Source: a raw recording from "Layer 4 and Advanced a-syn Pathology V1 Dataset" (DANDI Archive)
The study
Alpha-synuclein preformed fibrils, which seed Lewy-like aggregates, were injected into mouse primary visual cortex (V1), and neuronal calcium was imaged there in living mice months later. The collection covers layer 4 (Scnn1a-Cre:GCaMP8s mice, 3-6 months) and a late stage (Thy1-jRGECO1a mice, 11-13 months).

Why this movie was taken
It is one of many runs made to follow V1 activity. Thy1-jRGECO1a mouse 1226, 12 months after injection; the file does not say whether it received fibrils or was a control. The run is labelled DG, read as drifting gratings; stimulus times are not stored. Two-photon imaging of jRGECO1a, a red calcium indicator in excitatory neurons that brightens when they fire; it does not label aggregates. Left: fluorescence, fixed contrast. Right: same field, rise above each pixel's 30th percentile in this clip (dF/F), black 0% to white +27%; fine speckle is noise, embossed edges are tissue motion. The clip is a 59.6 s excerpt (raw frames 649-1248 of 1500, 10 per second), 4 averaged per frame (0.4 s), rigidly aligned and smoothed in time and space, so brief events are blurred. Bleaching is not corrected. No scale; orientation may be rotated or mirrored. Not chosen for content; it may be uneventful.

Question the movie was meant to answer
During a visual stimulation run, does calcium signal in V1 excitatory neurons change, and if so where and when?

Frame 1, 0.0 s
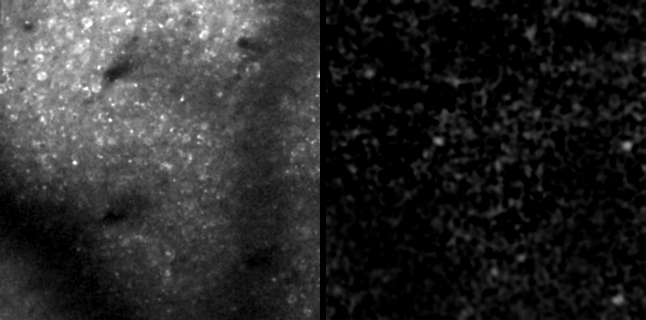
Excitatory neurons of mouse V1, mainly pyramidal cells expressing jRGECO1a from the Thy1 promoter, fill this field. When such a neuron fires, voltage-gated channels admit calcium, the indicator binds it and brightens, and the signal decays over hundreds of milliseconds as calcium is pumped out. In healthy V1, many of these cells prefer a particular grating orientation or direction, so a drifting grating should recruit a scattered subset. The run tests whether such responses appear at 12 months; with treatment and stimulus times unknown, neither pathology nor visual drive can be assigned to any event.

Somata show as rings, clearest in the brightest region, because the indicator occupies the cytoplasm and is largely excluded from the nucleus. Smaller steady puncta are probably processes, lysosomal indicator deposits, as reported for red GECIs, or age-related lipofuscin; they are not evidence of aggregates. Dark gaps and broad dim bands are probably blood vessels and the shadows of vessels above, where weak signal could hide activity.

The population is mostly quiet now. A few isolated, compact spots, including one in the close-up, rise modestly above baseline, consistent with sparse firing in individual cells or processes; one frame cannot show whether they are starting or decaying. No coordinated response is visible.

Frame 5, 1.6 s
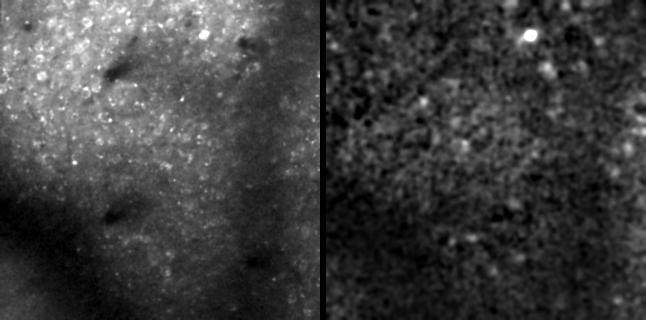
One excitatory neuron near the top of the field, beside the vessel-like gap, has begun firing strongly. Its soma is only faintly raised until 0.4 s, climbs by 0.8 s, exceeds the +27% display limit by 1.2 s and stays there at 1.6 s. A climb lasting several frames probably reflects a burst or sustained train of spikes that brings in calcium faster than pumps and exchangers clear it; spike number cannot be read from this signal.

A broader, weaker change follows: from 1.2 s a few other compact spots brighten, and by 1.6 s the tissue between somata rises too, by about 4-7%, most clearly in the central field and along the right margin. This neuropil signal probably sums calcium in many fine dendrites and axons, as local and long-range inputs become active together. A grating or a change in arousal could drive it. The tissue does not shift as it rises, and fine structure gains less contrast than the neuropil gains brightness, so motion or general brightening alone is a poor explanation. The spot highlighted earlier in the close-up was decaying.

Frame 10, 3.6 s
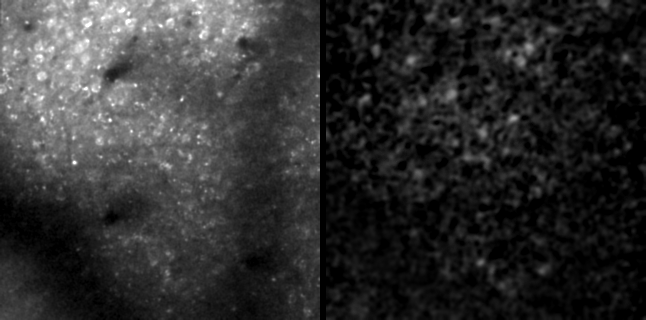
The strongly firing neuron near the top of the field stops its burst, and its calcium is cleared. Its soma is still bright but shrinking at 2.0 s, faint at 2.4 s and indistinguishable from its surroundings by 2.8 s. In other Thy1-jRGECO1a mice the signal halves within about 110-180 ms after a response (PMC6181368), so a fall spread over most of a second probably includes spikes that taper off as well as calcium extrusion and the averaging of these frames.

Activity does not stop with it but passes to other small groups. Compact sources beside the upper-left vessel-like gap and in the lower field peak around 2.4-2.8 s, then two central ones stand out around 3.2 s. Such turnover could reflect cells with different stimulus preferences or sparse spontaneous firing.

The diffuse neuropil signal falls by 2.4 s, partly returns at 3.2 s, and is low again by 3.6 s, when only weak spots remain. The tissue stays in register and fine structure does not gain contrast with the rebound, so a second, weaker wave of shared input is the likelier reading.

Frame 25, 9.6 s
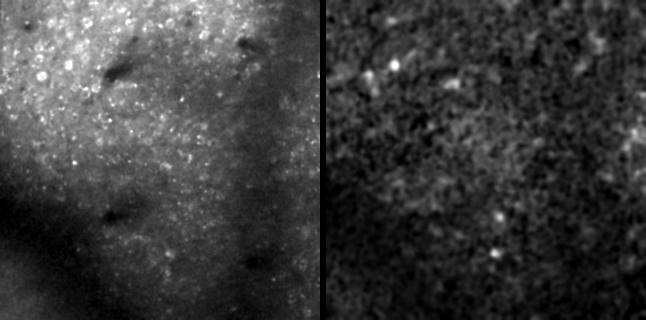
Scattered excitatory neurons take turns firing, and two wider bouts build on them, one at 6.8-7.2 s and one still developing at 9.6 s. A lower-field source peaks first at 5.6 s, followed by two different sources nearby at 6.4 s. By 6.8-7.2 s more cells are active together than at any other time in this interval: one near the top, several in the upper left and left-centre, and others at the right and below. Neuropil rises by about 5-8% with them, as expected of shared input. This bout is over by 8.0 s.

The lower-field source that fired at 5.6 s is bright again at 9.6 s, so it fires in separate bouts about 4 s apart. In the upper left, two somata light up between 8.8 and 9.6 s; one fills in clearly even in the raw fluorescence, as expected of a calcium rise in its cytoplasm. A source just below the vessel-like gap is already active at 8.8 s and persists. Neuropil rises again by 9.6 s, mainly in the centre and along the right margin. A grating or arousal could supply such input, but no stimulus timing links them.

The near-complete darkening at 4.8 s means signal at or below baseline, not silenced neurons. Fine structure is still sharp then, so falling neuropil probably explains much of it; the motion edges come afterwards, at 5.2-6.0 s.

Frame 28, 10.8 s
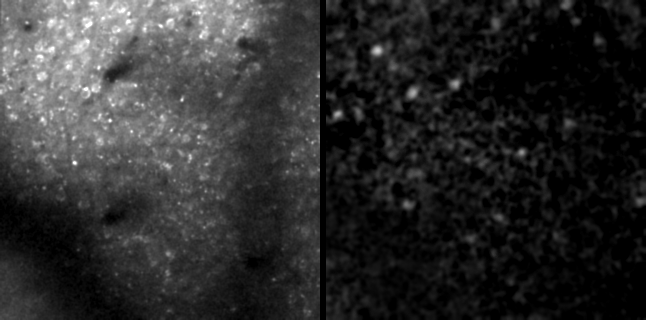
Neighbouring excitatory neurons in the upper-left cluster fire one after another, with their calcium peaks staggered. Of the two somata noted at 9.6 s, the one nearer the vessel-like gap is already falling by 10.0 s and gone by 10.4 s, while its partner peaks at 10.0 s and is lost by 10.8 s. Two more cells, faint at 10.0 s, peak at 10.4 s and then dim, and a source at the left margin joins them. This fits brief separate bursts, probably from cells with different stimulus preferences or spontaneous drive. With 0.4 s averages, the order cannot show that one cell excites the next.

The source below the gap stays active throughout, though weaker, suggesting more sustained firing. The lower-field pair fades after 10.0 s.

Central neuropil signal outlasts the first bursts, then drops sharply by 10.8 s, consistent with waning shared input. However, the fall is deepest on the right and includes vessel shadow, so a focus or brightness shift probably exaggerates it.

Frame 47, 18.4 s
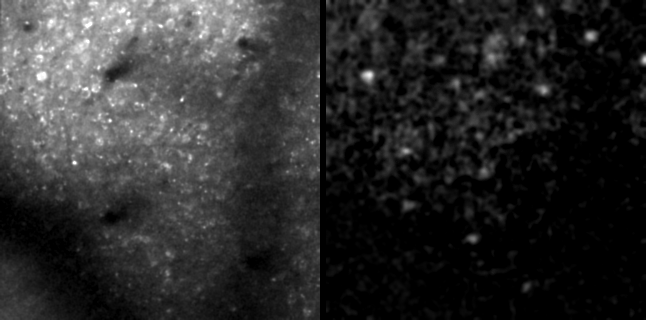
Excitatory neurons fire in three bouts separated by lulls, with different cells leading each. One upper-left soma rises alone at 11.2-11.6 s, by about 20% over its surroundings, while nearly everything else is at or below baseline, so its calcium entry is local. A lower-field neuron then peaks near 12.8 s, at about +46%, with right-margin and central sources, before a row of upper-left cells lights up at 13.6 s.

At 14.8-15.2 s a tight upper-left cluster fires together, several somata reaching the display limit, and is mostly cleared by 16.0 s. The third bout, at 16.8-17.2 s, is more scattered. Another upper-left soma, moderately active since 12.8 s, now exceeds the limit, visibly bright in raw fluorescence, and is still raised at 18.4 s, suggesting a longer spike train. The source below the vessel-like gap, quiet since 12.0 s, flares to about +46%, and right-margin cells join.

The lower-field neuron fires again, more weakly, at 17.2 s. With its earlier rises at 5.6 and 9.6-10.0 s, it recurs roughly every 4 s, which hints at shared drive, perhaps gratings or fluctuating arousal. At 16.0 s fine structure stays sharp, so the lull is probably mostly falling neuropil. At 18.4 s neuropil has dropped on the right and below but not in the upper left, so that loss is regional.

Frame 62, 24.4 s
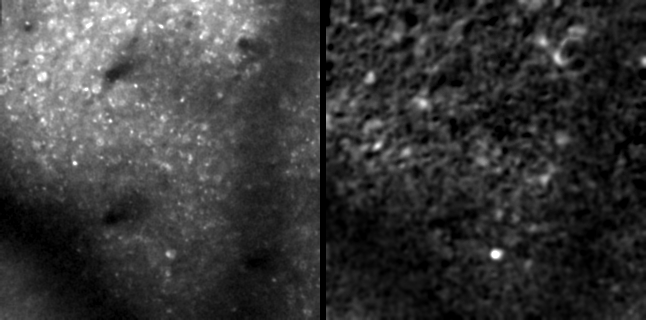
Excitatory neurons fire in shifting local groups, and one lower-field cell ends the interval with the strongest response. The bright upper-left soma is largely cleared by 19.2 s, and only sparse sources remain at 20.4 s. By 21.6 s several upper-left neurons are active together, including that soma, which is modestly raised again at 22.4 and 24.4 s. At 22.8 s a cell near the top and a source beside the vessel-like gap peak together; the second has short arms at 22.4-23.2 s, perhaps calcium in proximal dendrites or in neighbouring cells.

The lower-field neuron peaks at 21.2-21.6 s, dips at 22.4 s, peaks again at 23.2-23.6 s, and after a brief fall climbs past the display limit by 24.4 s, when its soma also stands out in raw fluorescence. Three bursts, the last the strongest so far, would explain this.

Neuropil signal rises in the centre and right at 22.8-23.6 s while the upper left stays low. Small tissue shifts begin at 22.0 s and fine structure loses some contrast, so this regional pattern is less secure than the somatic events. The 21.6 s cluster fits the suggested 4 s rhythm. The wider rise at 24.4 s is unreliable because streaks and a vessel-edge crescent indicate motion.

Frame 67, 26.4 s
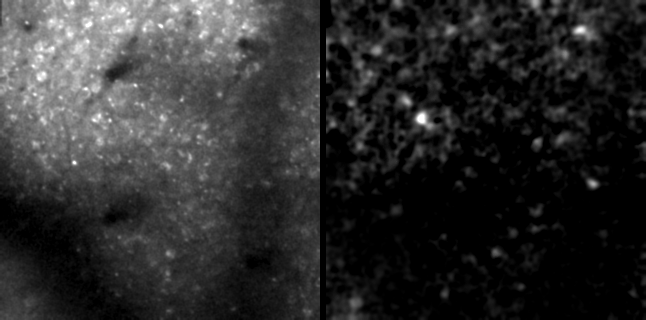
Strong firing passes from the lower-field neuron to a different excitatory neuron in the upper left. The lower-field cell reaches its highest calcium at 24.8-25.2 s, about 80% above its surroundings, then falls by roughly half every 0.4-0.6 s: it is still over the display limit at 25.6 s, a small spot at 26.0 s and nearly gone by 26.4 s. So its firing probably weakened by about 25.2 s, earlier than the saturated display suggests. Two cells between it and the centre brighten at 24.8-25.2 s and fade by 25.6 s, so their activity only overlaps with its burst.

The upper-left neuron is faintly raised at 25.6 s, exceeds the limit at 26.0 s and holds there. Its body fills in clearly in raw fluorescence, which supports real calcium entry.

Neuropil signal in the upper left is already raised by 24.8 s and broadest at 25.6 s, but here the imaging interferes: fine structure across the field loses about 6-16% of its contrast from 24.4 s onward, as a shift in focus would cause. The neuropil change, and weaker sources at vessel edges, therefore cannot be read as regional input with confidence.

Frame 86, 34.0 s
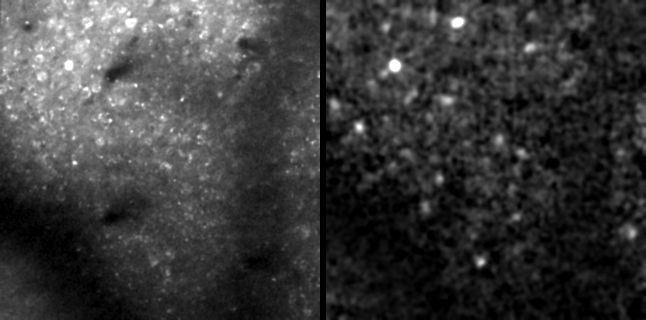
Excitatory neurons fire in two partial bouts, near 27.2 and 30.8 s, then go quiet before a wider group becomes active together at 34.0 s. As the upper-left neuron declines, a lower-field cell peaks at 27.2 s, about 60% above its surroundings; it lies between the centre and the neuron that dominated near 25 s, so it is a different cell. A soma in the dim lower-left corner fires at 26.8-27.2 s and visibly fills in. At 30.4-30.8 s the same lower-field cell is raised again beside a second source that nearly reaches the display limit, and only weak spots remain at 31.6 and 32.8 s.

By 34.0 s two upper-field somata exceed the display limit, and both fill in clearly in raw fluorescence where rings or dim cells stood before. This supports real cytoplasmic calcium entry, probably from spike bursts that began within the preceding 1.2 s. Weaker sources at the left margin, centre and lower field suggest shared drive reaching a sparse subset, from a grating, arousal or spontaneous network activity.

Neuropil rises too, by about 4-6%, while fine structure gains less. The darkening at 28.8 s is not evidence of silencing: it follows a return of sharp focus at 28.4 s, so a change in focal plane probably adds to any loss of neuropil signal.

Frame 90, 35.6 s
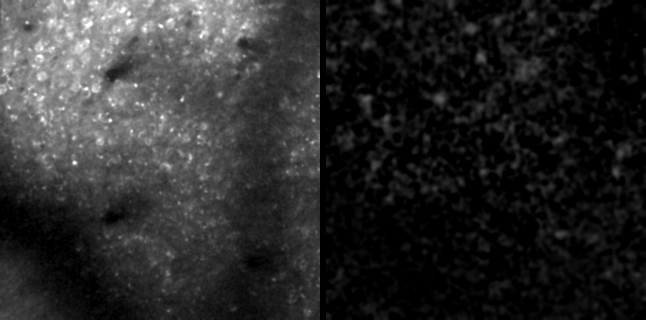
The joint bout ends as the excitatory neurons stop firing at different times and clear their calcium. Of the two brightest upper-field somata, the one nearer the top is already weak at 34.4 s and lost by 34.8 s. The upper-left one stays past the display limit through 34.4 s, shrinks at 34.8 s and is nearly gone by 35.2 s. They were high together, but the second probably fired longer or took on a larger calcium load. The lower-field source fades mostly by 34.8 s.

Two other sources below the upper-left soma emerge at 34.4 s, peak at 34.8 s and decline by 35.2 s. Recruitment therefore continues briefly as the first cells decay, which argues against one perfectly synchronous event, although shared input with differing cell preferences remains possible. A thin oblique line in the upper right at 34.8-35.2 s may be a calcium rise along a dendrite or axon, since the tissue is not shifting then; a vessel edge is the alternative.

Neuropil signal wanes more gradually, then drops sharply at 35.6 s, in tissue and vessel shadow alike. Fine structure keeps its contrast through that fall, so fading shared input explains it better than a change in brightness or focus.

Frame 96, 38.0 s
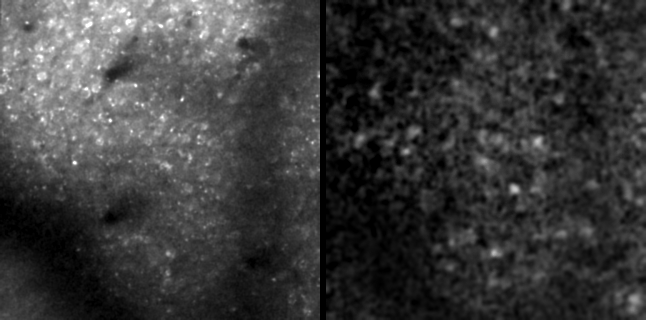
A new, weaker bout recruits a different set of excitatory neurons after a lull. The first source, beside the vertical vessel shadow in the upper right, is already faintly raised at 36.8 s while nearly everything else is at baseline. It is bright at 37.2-37.6 s and weak by 38.0 s. Because it emerges as a compact spot against a dark field, local calcium entry from a brief burst is more likely than general brightening.

Sources left of the upper-left vessel-like gap and at the right margin join by 37.2 s, and a lower-field one is strongest from 37.6 s. Two central sources peak last, at 38.0 s, so the cells again overlap without firing in unison.

Neuropil signal climbs from 37.2 s, mainly in the centre and right, where it reaches 6-10% by 38.0 s against about 2% in the upper left. The roughly 4 s spacing from the 34.0 s bout adds some support for recurring shared drive, whether gratings or internal state. The lull at 36.4-36.8 s is field-wide and includes the vessel shadow, but fine structure stays sharp and loses far less than the surrounding signal, so most of it is probably a true trough in neuropil calcium.

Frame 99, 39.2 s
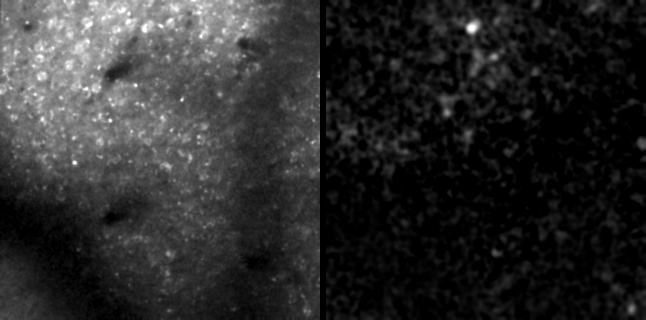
Activity moves from the central and lower field to excitatory neurons in the upper field. The lower central source holds its calcium through 38.4 s, then is nearly clear by 38.8 s. The lower-field source fades more slowly, and one in the lower right corner shrinks but persists.

Meanwhile, a source near the top of the field brightens at 38.4 s and stays high at 38.8 s. As it drops, the soma beside it climbs from moderate to near the display limit at 39.2 s, filling in visibly in raw fluorescence. That points to a real cytoplasmic calcium rise, probably a spike burst. Below the vessel-like gap, two adjacent sources overlap at 38.8 s, and only one remains, weakly, at 39.2 s. Such handovers could reflect different stimulus preferences or local spontaneous activity, and do not show neighbours exciting each other.

Neuropil signal collapses from 38.8 s, most on the right and below. Shared input may be waning, but vessel shadow darkens too, so a brightness or focus change probably contributes. Upper-field sources brightening against this fall cannot be explained by field-wide brightening.

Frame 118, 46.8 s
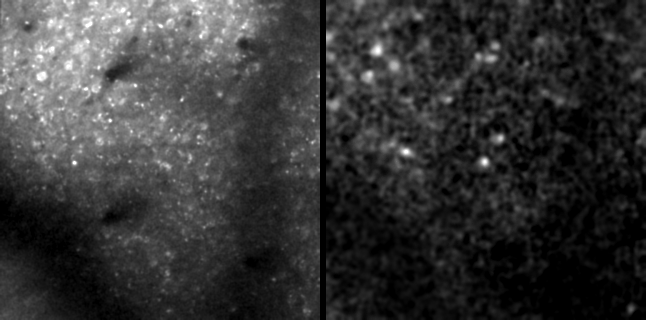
Excitatory neurons complete one bout centred on the lower field, go through a lull, and then fire in a different upper-left and central group. The lower-field neuron, barely raised at 39.2 s, is near or past the display limit from 40.4 to 41.6 s, peaks at 40.8-41.2 s about 65% above its surroundings, and is cleared by 42.4 s, consistent with a sustained train or closely spaced bursts. Weaker central and right-margin sources join it at 41.2-41.6 s.

The same neuron rises again, weakly, at 44.4-45.6 s, about 4 s after its large response. By 46.8 s it is quiet and three upper-left somata are active together; one, weakly raised at 44.4 s, visibly fills in raw fluorescence. A central neuron active at 43.2 s is high again, so some cells are re-recruited while others drop out. Differing stimulus preferences could explain this, as could spontaneous activity.

Neuropil rises with the new group, mainly in the upper and central field, suggesting regional shared input. At the 45.6 s darkening fine structure dims along with the tissue, so a brightness or focus change may contribute. The 4 s rhythm is best judged within single cells, because the larger bouts here involve different groups.

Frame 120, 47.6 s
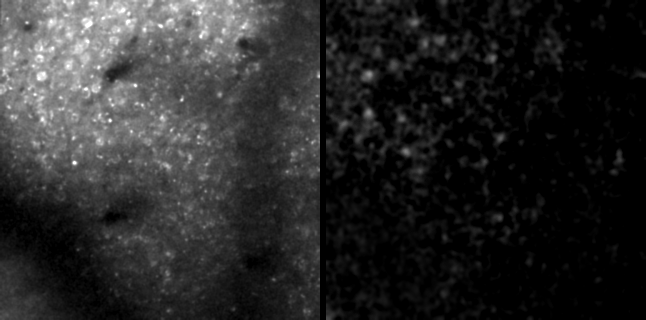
The upper-left and central group stops firing nearly together, and its calcium falls quickly after a last staggered phase. At 47.2 s the uppermost of the three upper-left somata and the lower of the two central sources are already dimming. The middle soma holds or rises slightly, and a source just below the vessel-like gap strengthens. By 47.6 s most have lost about half or more of their signal, with weak remnants in the third soma and the left-central source, which probably fired latest or carried the larger calcium load.

One source below that third soma emerges at 47.6 s against the falling background, so it may be a newly firing cell, though the rise is small and seen only once.

Neuropil signal drops first on the right, then almost everywhere, as expected if shared input wanes. Halving within one 0.4 s step is ordinary for this indicator: in other Thy1-jRGECO1a mice the signal halves in about 110-180 ms once spiking stops (PMC6181368). Fine structure stays sharp, so a true stop in firing and input explains most of the shutdown.

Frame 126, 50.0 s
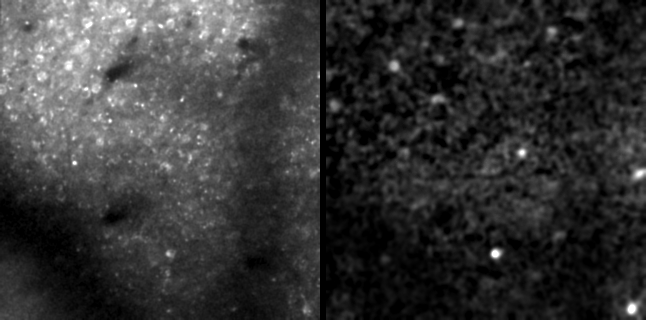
The apparent shutdown was only a lull: an upper-left excitatory neuron, weakly raised at 47.6 s, starts a strong burst, and firing then spreads to other regions. Its soma is beyond the display limit at 48.4-48.8 s, fills in clearly in raw fluorescence, and is mostly cleared by 49.6 s. The faint source below it, which I suggested might be newly firing, did not develop.

The lower-field neuron climbs later, from weak at 48.4 s to saturation by 49.2 s, and is still high at 50.0 s, supporting a longer spike train. Lower-right-corner, right-margin and central cells follow from about 49.6 s, while another upper-left cell appears at 50.0 s. Such staggering fits differing stimulus preferences or spontaneous drive.

Neuropil signal also moves, from the upper left at 48.0-48.4 s to the centre and right by 49.6 s. This suggests that shared input shifts regionally, although the broad rise at 50.0 s includes vessel shadow and a horizontal line, so motion or a brightness change probably contributes.

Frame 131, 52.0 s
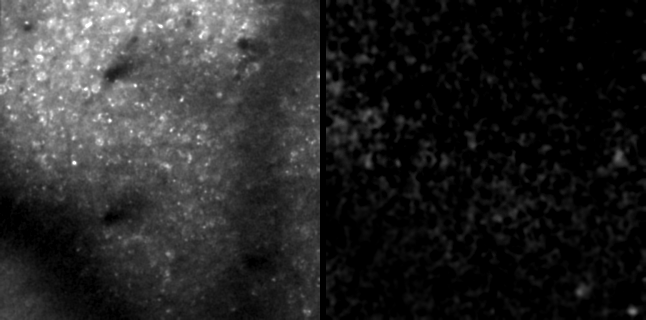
The bout passes from the lower field to two neighbouring upper-left excitatory neurons, then ends. The lower-field cell's calcium falls from beyond the display limit at 50.0 s to a weak spot at 50.4 s and is lost by 50.8 s. The upper-left cell that had just appeared is past the limit at 50.4-50.8 s and fills in clearly in raw fluorescence, so it probably fired a burst. Its neighbour, faint at 50.4 s, is bright at 50.8-51.2 s; both are weak by 51.6 s and gone by 52.0 s. The lower-right-corner cell clears more slowly, leaving a small remnant, perhaps after a longer train.

Neuropil signal is broadest at 50.4-50.8 s, then recedes from the right, lingering at the left until 51.6 s. That uneven retreat suggests regional input waning near the last active pair, though the final darkening reaches vessel shadow, so a brightness or focus change probably deepens this lull.

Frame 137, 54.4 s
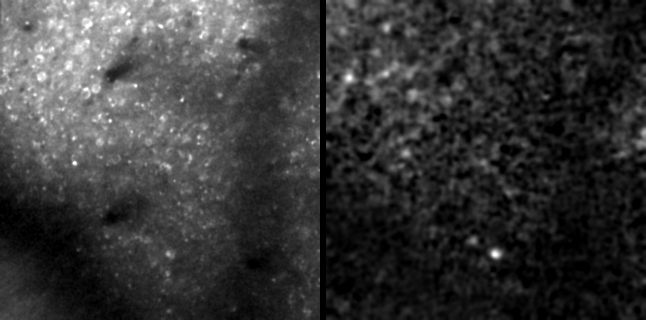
A new bout begins with a few excitatory neurons firing during the deepest part of the lull, before the wider network signal returns. The lower-field neuron that fired strongly near 50 s, recognisable by its identical position, rises at 52.8 s against a nearly dark background. It is near the display limit by 53.6 s and stays high at 54.4 s as its soma brightens in raw fluorescence, consistent with a sustained spike train, again about 4 s after its previous response. A weaker neighbour joins at 54.4 s.

A source near the top, left of the right-hand vessel shadow, also starts at 52.8 s, peaks at 53.2 s and is weak by 54.0 s, suggesting a shorter burst. A second source nearby and a left-central one peak at 53.6 s, and another near the left margin brightens only at 54.4 s.

Neuropil signal rises first at the right margin, then across the upper left by 54.4 s, while the lower field lags. Regional input could explain this spread, though small tissue shifts at 53.2-54.4 s may contribute to the abrupt last step. The roughly 4 s gap since the 50.4 s bout modestly supports recurring drive.

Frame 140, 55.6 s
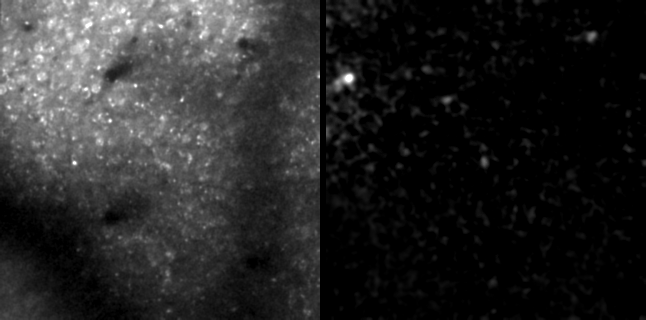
Firing passes from the lower field to a left-margin excitatory neuron, which outlasts the rest of the bout. The lower-field cell dims from 54.8 s and is nearly clear by 55.2 s. The left-margin source, which had only just brightened, is past the display limit by 54.8 s, peaks near 55.2 s about 60% above its surroundings and is still bright at 55.6 s, suggesting a longer or stronger spike train.

Three compact sources, one below the vessel-like gap and two more central, become bright together at 54.8 s and are weak or lost by 55.6 s, consistent with briefer bursts under shared drive. A source in the upper right, faint at 54.8 s, persists at 55.6 s against the darkening background, so its calcium rise is probably local. The branched signal beside the gap could be dendritic calcium or vessel-edge motion.

Neuropil signal peaks at 54.8 s and recedes from the right and below, lingering at the left as in the previous bout: at 55.2 s it is still up by about 4% on the left but at baseline on the right. Waning regional input fits. Fine structure hardly changes through the darkening at 55.6 s, so brightness or focus can explain only a small part of it.

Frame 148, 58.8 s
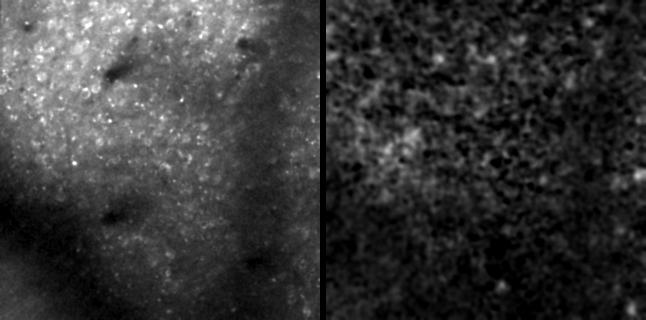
The lower-field excitatory neuron starts the next bout, and firing then moves to other cells. The left-margin neuron clears most of its calcium by 56.8 s. The lower-field cell, barely raised then, reaches or exceeds the display limit at 57.2-57.6 s, and its soma brightens in raw fluorescence, consistent with a spike burst. Its signal is lost by 58.4 s, when a different source just below it appears. It occupies the same position as the neuron that fired near 50 and 54 s, so one cell has now burst three times about 4 s apart, which strengthens the case for recurring drive, from gratings or internal state.

A left-central source and another at the left margin brighten at 57.2-57.6 s, and a more central one climbs from 57.6 s. By 58.4-58.8 s, upper-field, right-margin and lower-right-corner sources are active instead.

Neuropil signal rises most in the left-central field at 58.8 s, perhaps from regional input. However, the tissue is drifting slightly and fine structure is a little less sharp, so motion or noise may inflate this last rise.

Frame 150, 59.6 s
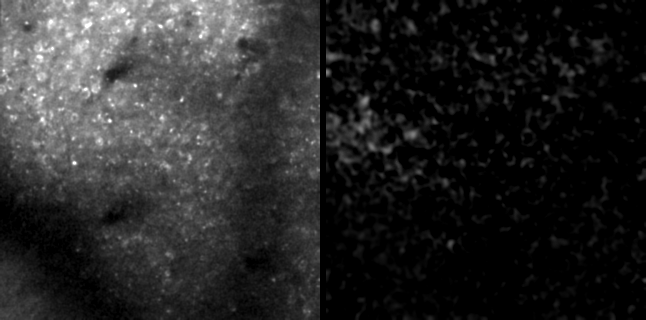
The bout contracts onto a left-central group of excitatory neurons and then wanes as the clip ends. Two neighbouring sources there sharpen and peak at 59.2 s, just as the right-margin and lower-right-corner cells fade and the source low in the field is lost. By 59.6 s the pair has dimmed to remnants, and a source nearer the left margin stays weakly raised. Brief bursts followed by calcium clearance would explain this. The peaks stay below the strongest earlier responses, and neither soma clearly fills in in raw fluorescence.

Neuropil signal recedes from the right and below and lingers at the left, at about 6% against 2% on the right at 59.2 s, as it did near 51 and 55 s. This supports a real regional component in the left-central rise that I doubted at 58.8 s. Fine structure changes little through the final fall, though this last image is noisier.

Overall, sparse, shifting groups fire in bouts that recur about every 4.0 s. The lower-field neuron rises near the same phase in 12 of the 15 cycles, with very different strengths. Regular timing with variable strength is what a repeating grating of changing direction could produce; without stimulus times, an internal rhythm remains possible.

